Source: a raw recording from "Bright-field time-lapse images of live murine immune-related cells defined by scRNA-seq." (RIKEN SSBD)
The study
Single live mouse cells were filmed in bright field (Nikon Ti2-E, 20x objective), then isolated by an automated cell picker and profiled by single-cell RNA sequencing, which gave each cell its type. One set covers three cell lines (T cell, leukemia, hematopoietic progenitor); the other covers primary peripheral blood mononuclear cells (CD4+ T, CD8+ T and B cells).

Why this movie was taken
It is one of many single-cell recordings, collected so that label-free images can be paired with a sequencing-defined type; it was not chosen for a particular event. It shows one primary blood B cell. No treatment, stimulus or control is recorded; medium, temperature and substrate are unknown. Greyscale transmitted light, one focal plane, no reporter: brightness is optical contrast and depends on focus. 30 frames, 1 min apart, 0 to 29 min, no printed clock. The field is a 32 x 32 µm crop, enlarged 4x (bicubic) to 400 x 400 px, 0.08 µm per pixel, with fixed contrast and no frames dropped or averaged. The crop appears re-centred on the cell in each frame (inferred), so travel across the dish cannot be read. Any other cell in view is of unknown type.

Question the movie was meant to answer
What do the outline, size and internal bright-field texture of this B cell look like over 29 min, and do they change or stay the same?

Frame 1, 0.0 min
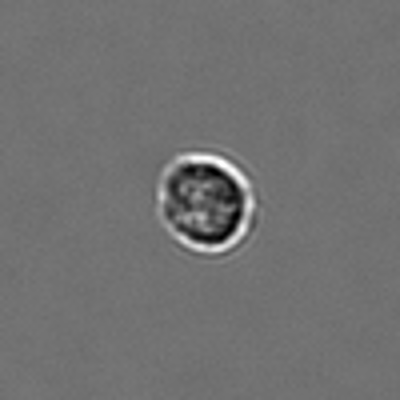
This is a single primary blood B cell, a lymphocyte whose nucleus fills most of the cell and leaves only a thin shell of cytoplasm with few mitochondria and vesicles. In other work, circulating B cells are mostly small, resting and non-dividing: a cortex of actin and myosin, linked to the membrane by ezrin-type proteins, keeps them rounded and carries short microvilli, while B-cell receptors survey for antigen. Chemokine or antigen can make them polarise, crawl or spread, but stimulation is not required for membrane activity: cells of a mouse B-lymphoma line form ruffles constitutively before any antigen is added (PMC11502673). No stimulus is recorded here, so the movie asks how stable the cell's outline, size and texture are over half an hour if left alone, as a label-free counterpart to its RNA profile.

At the start the cell is compact and unpolarised, about 8.4 by 7.5 µm to the outside of its bright edge, small enough for a resting lymphocyte. Its edge is slightly oval with one blunt corner, and has no bleb, lamellipodium or trailing uropod, and no neighbour touches it. The unbroken boundary suggests an intact membrane, though bright field cannot prove viability. The mottled interior probably combines clumped heterochromatin with organelles lying above or beside the nucleus; without a nuclear label the two cannot be separated, and focus affects how strong the mottling looks.

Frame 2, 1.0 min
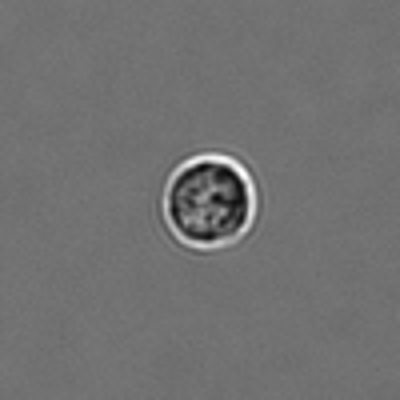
The B cell rounds up within a minute: the oval with a blunt corner, 8.4 by 7.5 µm, becomes nearly circular, about 7.8 by 7.4 µm, and its rim is more even all the way round, apart from a slight flattening on one side. Probably actomyosin tension in the cortex drew the corner in, since cortical actin turns over in tens of seconds in other cells.

The interior argues against the alternative, that a loose cell simply rolled to show a different profile. Much of the mottling carries over from the first frame if the cell has turned by only about 10 degrees in the plane of view, with the central dark spot and its band to the edge becoming more distinct. So the nucleus and organelles seem to have stayed nearly in place while the outline relaxed around them, with a small turn or focus shift sharpening part of the pattern. The cell forms no protrusion or bleb, so nothing here indicates polarisation or activation.

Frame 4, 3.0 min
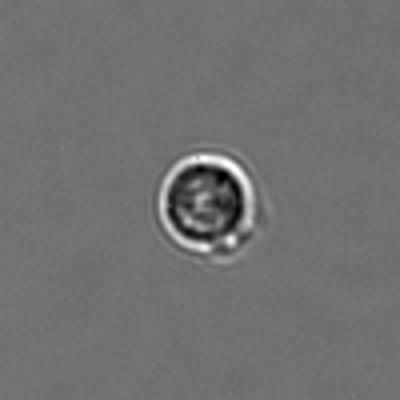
The B cell has broken its round symmetry: between 2 and 3 min it pushes out a small, low protrusion from one side, about 3 µm wide at its base and 1 µm high. Until 2 min the outline stayed round. The protrusion forms where the edge was slightly flattened at 1 min, so the cortex there may have been different beforehand.

A faint arc also lies just outside the neighbouring edge, which would fit a thin membrane sheet. Actin polymerisation could push out such a sheet within a minute; a bleb, where membrane lifts off the cortex under internal pressure, is the main alternative. The uneven, patchy base and faint arc lean toward a thin ruffle, but a particle sticking to the cell is not excluded.

The main body keeps its size, and its interior hardly moves: the mottling of 1 min is still recognisable, in the same orientation, at 2 and at 3 min. The cell was therefore not rolling when the bump appeared, so the bump is unlikely to be an older fold carried into view. It also shows that this interior can hold its pattern for at least two minutes. One frame cannot separate early polarisation from a brief fluctuation, nor show activation.

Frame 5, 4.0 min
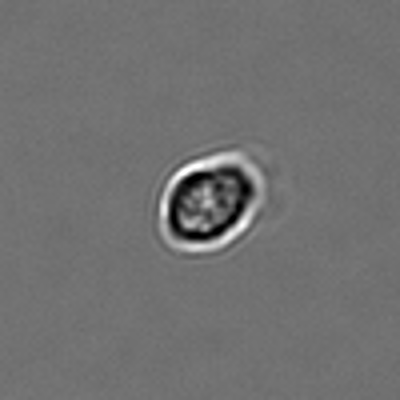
The B cell elongates within a minute: the round body has become an oval roughly 9 µm by 7 µm with one narrower end. A very faint veil reaches about 2 µm beyond that end, on the side where the thin arc lay at 3 min. This strengthens the reading of a thin membrane sheet, probably a lamellipodium pushed out by branched actin, with actomyosin squeezing the rest of the body into an oval. The dark inner margin takes on the same oval shape, and because the nucleus fills most of a lymphocyte it has probably been deformed too; the mottling shows no alignment of its own and can no longer be matched to the pattern held from 1 to 3 min.

The small bump at 3 min is gone and lies off the new axis, so it was a brief fluctuation or a passing particle rather than the founding front. A rolling oval cell could change profile this way, but would not explain a veil at one end. One elongated frame does not establish a front and rear, and without positional data or a known stimulus, crawling and activation remain unproven.

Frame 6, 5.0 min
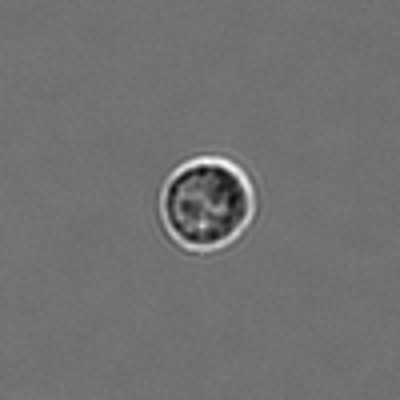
The B cell has abandoned the elongated shape within a minute: the oval body is again nearly circular, about 7.5 µm across, and the faint veil beyond its narrow end is no longer visible. Probably the actin supporting that thin sheet disassembled and the membrane was drawn back, while cortical tension restored the round form. This looks like a brief protrusive episode lasting a minute or two.

The nucleus, if it was squeezed with the body at 4 min, has presumably recoiled with it, since the dark inner margin is round again. The interior now shows broad dark patches and one small bright spot that I cannot match to earlier features. Rolling or lifting of the cell could contribute, and the thinner dark rim suggests its height relative to focus changed. The remaining slight flattening on one side, about 0.2 µm deep, may be residual deformation. No bleb or swelling suggests injury.

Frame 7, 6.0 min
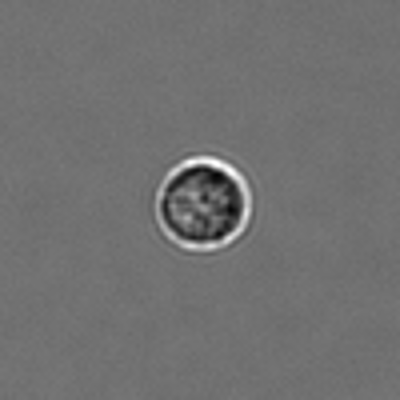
The B cell stays close to round but does not get any rounder this minute. The outline is still about 7.8 by 7.5 µm, with a shallow flattening of under 0.2 µm left at one edge, much as at 5 min. Most of the recoil was therefore over by 5 min, and the cortex is relaxing the remainder slowly, if at all, under near-even actomyosin tension. No veil or bump has formed anew, which supports reading the 3 to 4 min activity as a short episode rather than the start of sustained crawling.

The interior has not settled in the same way. The broad dark patches have given way to somewhat finer mottling with a small dark spot near the centre, and I cannot match the two patterns even allowing for a turn. The same side stays darker, with the brightest rim, as in the earlier rounded frames, so this is probably uneven illumination and says little about whether the cell rolled. A roll or tilt, organelles shifting over the nucleus, or a slight change in focal height could all contribute, so I would not read the finer texture as chromatin remodelling.

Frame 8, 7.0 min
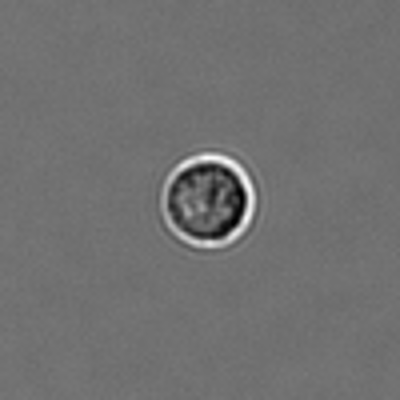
The B cell completes its rounding at 7 min: the outline is close to a true circle, about 7.5 µm across and within about 0.1 µm of it all round, with no new veil, bump or bleb. The last shallow flattening has taken two to three minutes to fill, against under a minute for the main recoil. That fits cortical tension that is now balanced around the cell, and suggests that the earlier protrusion has not started a crawling programme.

The interior still shifts. A short dark streak lies near the centre where there was a spot, but the pattern as a whole cannot be matched to 6 min, so I cannot say whether they are one structure. The cell may have turned or tilted, or organelles may have moved over the nucleus. The rim is crisper than at 6 min, and a small focus change could contribute to that and to the thick dark inner rim on the usual side.

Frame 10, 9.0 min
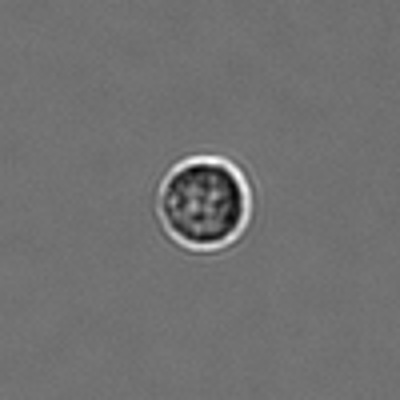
The B cell keeps its round body of about 7.5 µm while the appearance of its edge changes for a minute and recovers. At 8 min the bright rim fades over several micrometres opposite the darker side, with a small spur at one end of the gap. By 9 min the rim is continuous again, leaving a thinner, slightly pointed stretch there.

The rim also weakens all the way round at 8 min, by about a fifth even on its brightest side, and the side where it vanishes is the one where it has been faintest in the other rounded frames. So the cell has probably lifted, sunk or tilted relative to focus, which would make the weakest stretch disappear first. Only the spur points to something local, perhaps a low membrane fold raised by actin or a small bleb. The rim recovers without swelling, which argues against lasting rupture. Unlike at 3 to 4 min, nothing here clearly shows the cortex pushing outward.

The interior mottling rearranges each minute and its dark spots cannot be matched, so slight rotation or organelle movement remains likelier than chromatin change.

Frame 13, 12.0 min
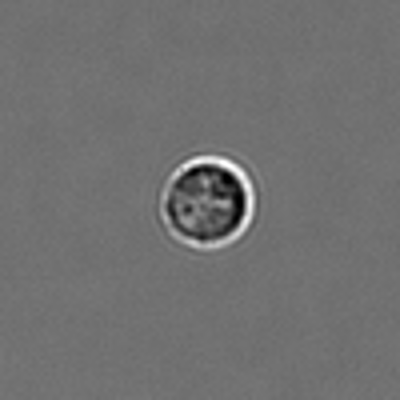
The B cell spends these three minutes round and uncommitted, still about 7.5 µm across. The slight point left at 9 min has smoothed out by 10 min, and from 10 to 12 min the edge stays within about 0.2 µm of a circle, closest of all at 11 min. Cortical tension probably keeps restoring the sphere, and no veil or bleb shows that protrusion has resumed.

The interior is far less stable than the outline. A dark patch between the centre and the darker edge at 10 min probably becomes the compact bar at 11 min, but by 12 min a pale streak lies there, a separate dark spot has appeared across the cell, and the pattern cannot be matched even after turning it. A loosely held cell turning out of the plane of view, or organelles moving over the nucleus, could do this without any shape change.

The darker side persists through this turnover, so it may come partly from uneven illumination.

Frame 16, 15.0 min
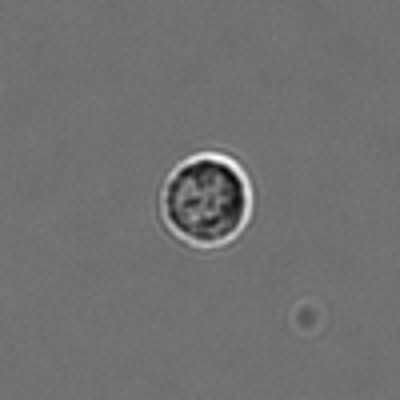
The B cell stays round and uncommitted, still about 7.5 µm across, with only shallow edge changes that its cortex appears to even out. A slight notch at 13 min has gone by 14 min, when a short stretch elsewhere on the rim blurs. By 15 min that stretch is sharp again and the outline is faintly angular and slightly oval. These are near the limit of what can be resolved, so they fit small cortical fluctuations or a tilting cell, not a new front.

The interior keeps rearranging: a pale spot near the centre at 13 and 14 min may be one structure, but several short dark bars replace the pattern at 15 min. Turning or organelle movement remains likely.

A rounded body about 3 µm wide enters at 14 min and comes about 5 µm closer by 15 min. It is out of focus, so probably a platelet or debris floating at another height. Diffusion or flow could explain the approach; the B cell shows no protrusion toward it and they do not touch.

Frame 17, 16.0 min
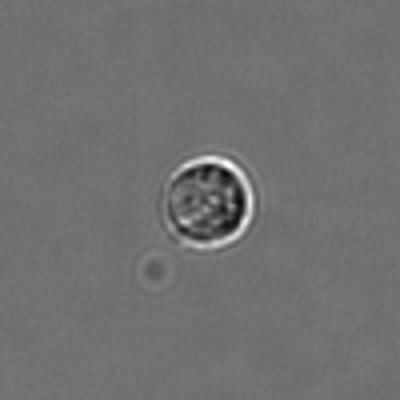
The B cell's edge thins again on one side while the body stays round, about 7.5 µm across. Over several micrometres opposite the darker side, the bright rim nearly disappears and the cytoplasm behind it looks paler and flatter. The rest of the rim keeps its strength, so this is not simply a whole-cell focus change. The cell margin may have flattened there, perhaps as a low actin-driven fold. However, this is also the side where the rim has been weakest in nearly every rounded frame, as it was when it faded at 8 min. A small tilt would erase the rim there first, so the repeat does not show a repeatedly active site in the cortex. The interior matches the 15 min pattern only loosely, which leaves room for a slight tilt.

The out-of-focus body moves about 13 µm relative to the cell, to within roughly 2 µm of its edge. That is about twice the expected diffusion for a 3 µm particle, but the step also includes the loose cell's own motion, so flow is possible rather than shown. The body lies near one end of the faded stretch, but no contact is visible, and the 8 min fading happened without it.

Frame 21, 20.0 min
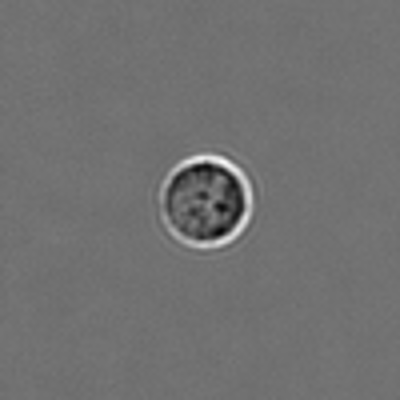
The B cell's thinned margin recovers within a minute and the cell stays round and uncommitted to 20 min, still about 7.5 µm across. At 17 min its rim is continuous again, with only a slight flattening on the formerly faded side that is gone by 18 min, and it is almost perfectly circular at 20 min. A low actin fold that collapsed, with cortical tension smoothing the edge, fits this, as does a brief tilt; no front or bleb follows.

The small body lies about 10 µm from its 16 min position at 17 min, farther from the cell, and is out of view by 18 min, so it did not stick.

Inside, a dark spot beside the centre may persist from 17 to 18 min, but a streak and then separate spots replace it. Turning or organelle movement remains likeliest, with no lasting trend in texture.

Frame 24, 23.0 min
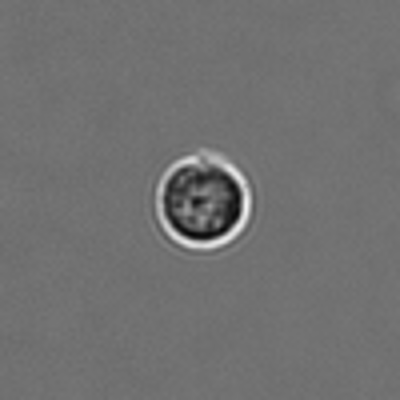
The B cell's margin becomes active again after the quiet at 20 min, while the body stays round at about 7.5 µm. At 21 min the cell only flattens slightly on one side. By 22 min a faint arc and a small dark gap lie just outside that stretch, and by 23 min a low flap about 3 µm long and under 1 µm high rises next to a notch, some 2 to 3 µm further round the edge. Probably actin is lifting a thin membrane ruffle that spreads sideways or re-forms nearby. Cell turning could also carry one fold round, and a small bleb or a stuck particle is not excluded. Unlike at 4 min, the body does not elongate, so the activity looks confined to the margin.

A dark spot near the centre may persist from 21 to 23 min, changing shape, though the surrounding mottling rearranges. The dark inner rim now extends to another part of the edge, so uneven illumination alone does not explain it.

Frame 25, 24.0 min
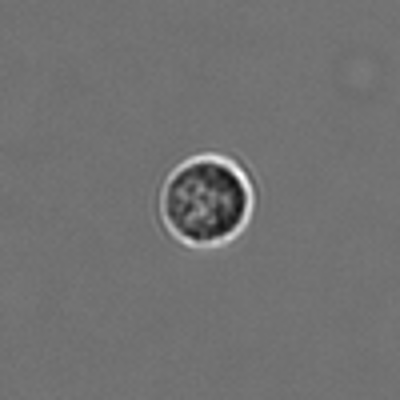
The B cell takes back its marginal flap within a minute: both the flap and the notch beside it are gone, and the rim is continuous there while the body stays about 7.5 µm across. Probably the actin holding up a thin ruffle disassembled and cortical tension drew the membrane flush. A stuck particle that detached, or a fold carried over the top of a turning cell, would look the same. As in the earlier episodes, the excursion is short and founds no front. The outline is faintly angular, and a short stretch roughly opposite the old flap has a blurred rim, too slight to call a new protrusion.

The dark central spot has given way to finer mottling, and the thick dark inner rim has thinned on the side away from the flap. This pattern suits the cell turning or tilting better than chromatin remodelling.

A faint, defocused body appears about 12 µm from the cell's edge, probably debris or a platelet at another height; nothing shows the B cell responding to it.

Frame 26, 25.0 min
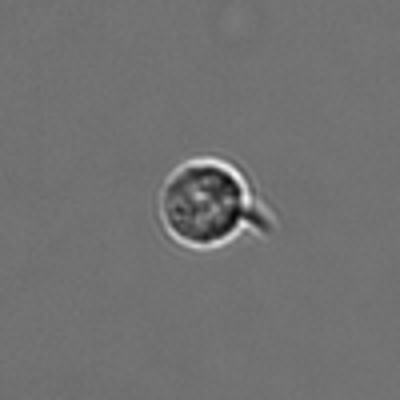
The B cell now makes its clearest protrusion so far: within a minute a straight, parallel-sided projection extends about 2.5 to 3 µm from one side, while the body stays round at about 7 to 7.5 µm. The bright rim opens at its base, and its dark core joins the dark cell margin, so it is probably an extension of the cytoplasm rather than something lying nearby. Actin polymerisation could build this length in under a minute. A bleb would more likely be rounded, and a core about 0.7 µm wide is too thick for one microvillus, so I favour a stout actin-rich process or a ruffle seen edge-on. A rod-shaped bacterium or fragment stuck to the cell would look similar; persistence or retraction may help decide.

Unlike at 4 min, the body does not elongate, so whole-cell polarisation is not shown. The interior pattern has changed again, compatible with turning. The floating body probably remains about 11 µm away, so it is unlikely to be the projection.

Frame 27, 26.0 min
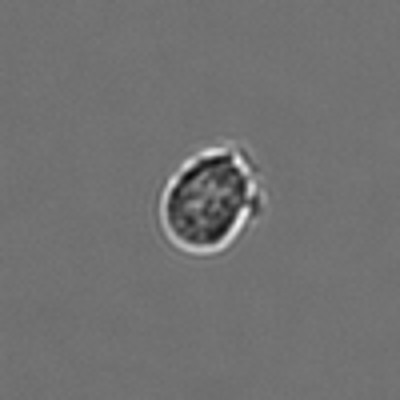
The B cell has deformed as a whole within a minute: the round body is now an oval roughly 9 µm by 7 µm, with one end drawn to a blunt corner and a flattened flank below the 25 min projection site. Uneven actomyosin contraction is a likely cause, probably deforming the nucleus too, because it fills most of a lymphocyte. A loose cell turning to show another profile could contribute.

The straight projection is down to a dark knob about 1 µm long beside a gap in the rim, on the same side. Shortening favours a cell-made process being withdrawn over a stuck rod, though a rod tilted toward the viewer would also look short. A thin dark strip now lies outside the edge near the corner, probably a second low membrane fold.

The oval's long axis runs roughly across the old projection, so that process did not become the front. This is the strongest deformation since 4 min, but one frame cannot show lasting polarity or crawling.

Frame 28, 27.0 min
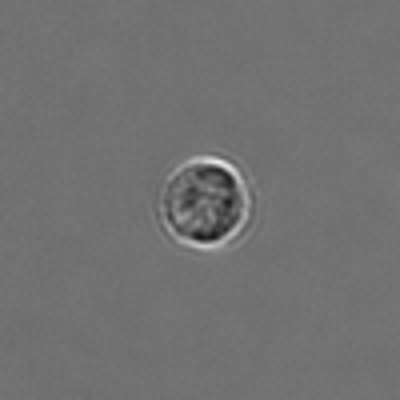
The B cell undoes a strong deformation within a minute: the 9 by 7 µm oval is again nearly circular, about 7.5 µm across, and the knob, the gap in the rim and the outer strip are all gone. Probably the actin in the projection and fold disassembled while cortical tension pulled the body back toward a sphere, as at 4 to 5 min. The loss of the knob fits withdrawal of a cell-made process, begun by 26 min, better than a stuck rod, though detachment or turning out of view remains possible.

The blunt corner was therefore not a lasting front. This second recovery suggests the cell can deform strongly without settling into polarity.

The cell has not fully returned to its earlier look, however. Its rim is weaker all the way round than in any earlier frame, with about 60% of its usual contrast and least on the side away from the old projection, and the mottling is fainter too, though no coarser. A cell sitting at another height, or flatter or tilted, could cause both, so this need not mean a change in chromatin. A loss of dense cytoplasm would also lower contrast; slight angularity remains at the edge, but no bleb or swelling suggests injury.

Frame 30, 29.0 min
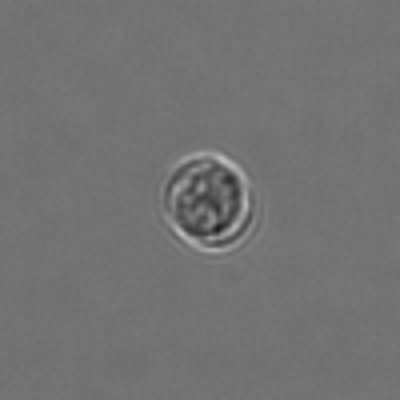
The B cell deforms again straight after rounding at 27 min, so that recovery was a pause within a more active late phase. At 28 min one edge is drawn to a point between flattened flanks, with faint irregular fringes and a small dark patch outside. Thin ruffles pushed out by actin would fit, while uneven cortical contraction could make the angles.

By 29 min the point is gone and the cell is an oval of about 8 by 7 µm. A smooth crescent about 1 µm thick lies outside an inner boundary, near the earlier dark patch. It could be a cytoplasm-filled fold or a broad bleb, with the inner line marking old cortex or the nuclear edge. A thinner crescent roughly opposite means the cytoplasmic shell around the nucleus, seen at another focus or tilt, is also possible.

The fading begun at 27 min deepens and lasts: in both frames the rim has about half its usual contrast all the way round, and the interior is paler and less mottled than in any frame before 27 min. The cell may have moved through focus or flattened as it became active; leakage of dense cytoplasm from an injured cell would look similar, and viability is not shown.

Over 29 min the cell keeps nearly the same size, but its outline fluctuates and its texture rarely holds for more than a minute or two. The movie ends before this shape resolves, and shows neither sustained polarity nor proven activation.

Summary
A small B cell is mostly nucleus inside a thin cytoplasmic shell. In other work, tension in its actin-myosin cortex keeps it rounded, while local actin assembly or cortical weakening lets the membrane push out; B-lymphoma cells ruffle even without antigen (PMC11502673). Here the cell was usually round, about 7.5 µm across, and left that shape briefly. It formed a small bump at 3 min, became a 9 by 7 µm oval with a faint veil at 4 min, was nearly round at 5 min and fully so by 7 min. Its rim faded at 8 and 16 min and recovered within a minute, on the side where the rim was weakest almost throughout, so tilt or focus may explain this better than a repeatedly active cortex. A late active phase brought a low flap (22 to 23 min), a straight projection (25 min), a second oval (26 min), rounding (27 min), a pointed edge (28 min) and an oval with an outer crescent (29 min). Actin-driven ruffling opposed by cortical tension probably explains most of the outward shapes. Blebs remain possible, since they grow within tens of seconds and can be retracted by a re-formed cortex (PMC9337749), which one frame a minute cannot resolve. No lasting front formed, and neither crawling nor activation was shown.

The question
The movie answers the question partly. Outline: usually a smooth, near-circular edge, within about 0.1 to 0.2 µm of a circle (7, 11, 20 min), interrupted by short deformations, clearest at 4, 25, 26, 28 and 29 min. Size: the projected width changes little, with no sustained growth or shrinkage, though one focal plane cannot give volume. Texture: mottled throughout. The pattern is recognisable from 0 to 3 min with at most a small turn, then mostly changes from one minute to the next. Its strength shows no clear trend until 26 min; from 27 to 29 min the rim drops to about half to 60% of its usual contrast and the interior pales. What the texture represents stays unresolved, because turning, organelle movement and focus cannot be separated. One cell cannot define B cells generally: of three other blood B cells in the set, one stays mostly round with brief small knobs, while two change shape repeatedly.

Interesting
1. Most deformations reverse within one or two minutes, and they cluster at 3 to 4 min and after 21 min. The cortex may be excitable, or the cell may be starting to adhere or reacting to light or handling. I am fairly sure of the reversals, but unsure of the clustering and its cause. Another B cell of the set repeatedly makes similar straight projections, which favours a cell-made process over a stuck rod at 25 min. Film Lifeact-expressing B cells every few seconds, vary light dose and substrate, and inhibit Arp2/3 or myosin II.

2. The interior pattern can hold for two to three minutes (0 to 3 min) yet be replaced in one while the outline stays round (11 to 12 min). The whole cell may turn out of the plane, or the nucleus or organelles may move inside it. The change is clear; the cause is uncertain. Label DNA and mitochondria, attach a surface bead, and take fast z-stacks.

3. From 27 min the cell loses contrast all round, and at 29 min a smooth crescent about 1 µm thick lies outside an inner boundary. The loss is clear and lasts to the end; its cause is not. The cell may have shifted in focus, flattened while ruffling, or begun to lose dense cytoplasm. Another blood B cell that changes shape vigorously throughout also has a faint rim, so low contrast alone does not mean injury. The crescent could be a broad bleb, a cytoplasmic fold, or the shell beside an off-centre nucleus. Film longer with membrane, DNA and actin labels plus a viability dye and z-stacks.

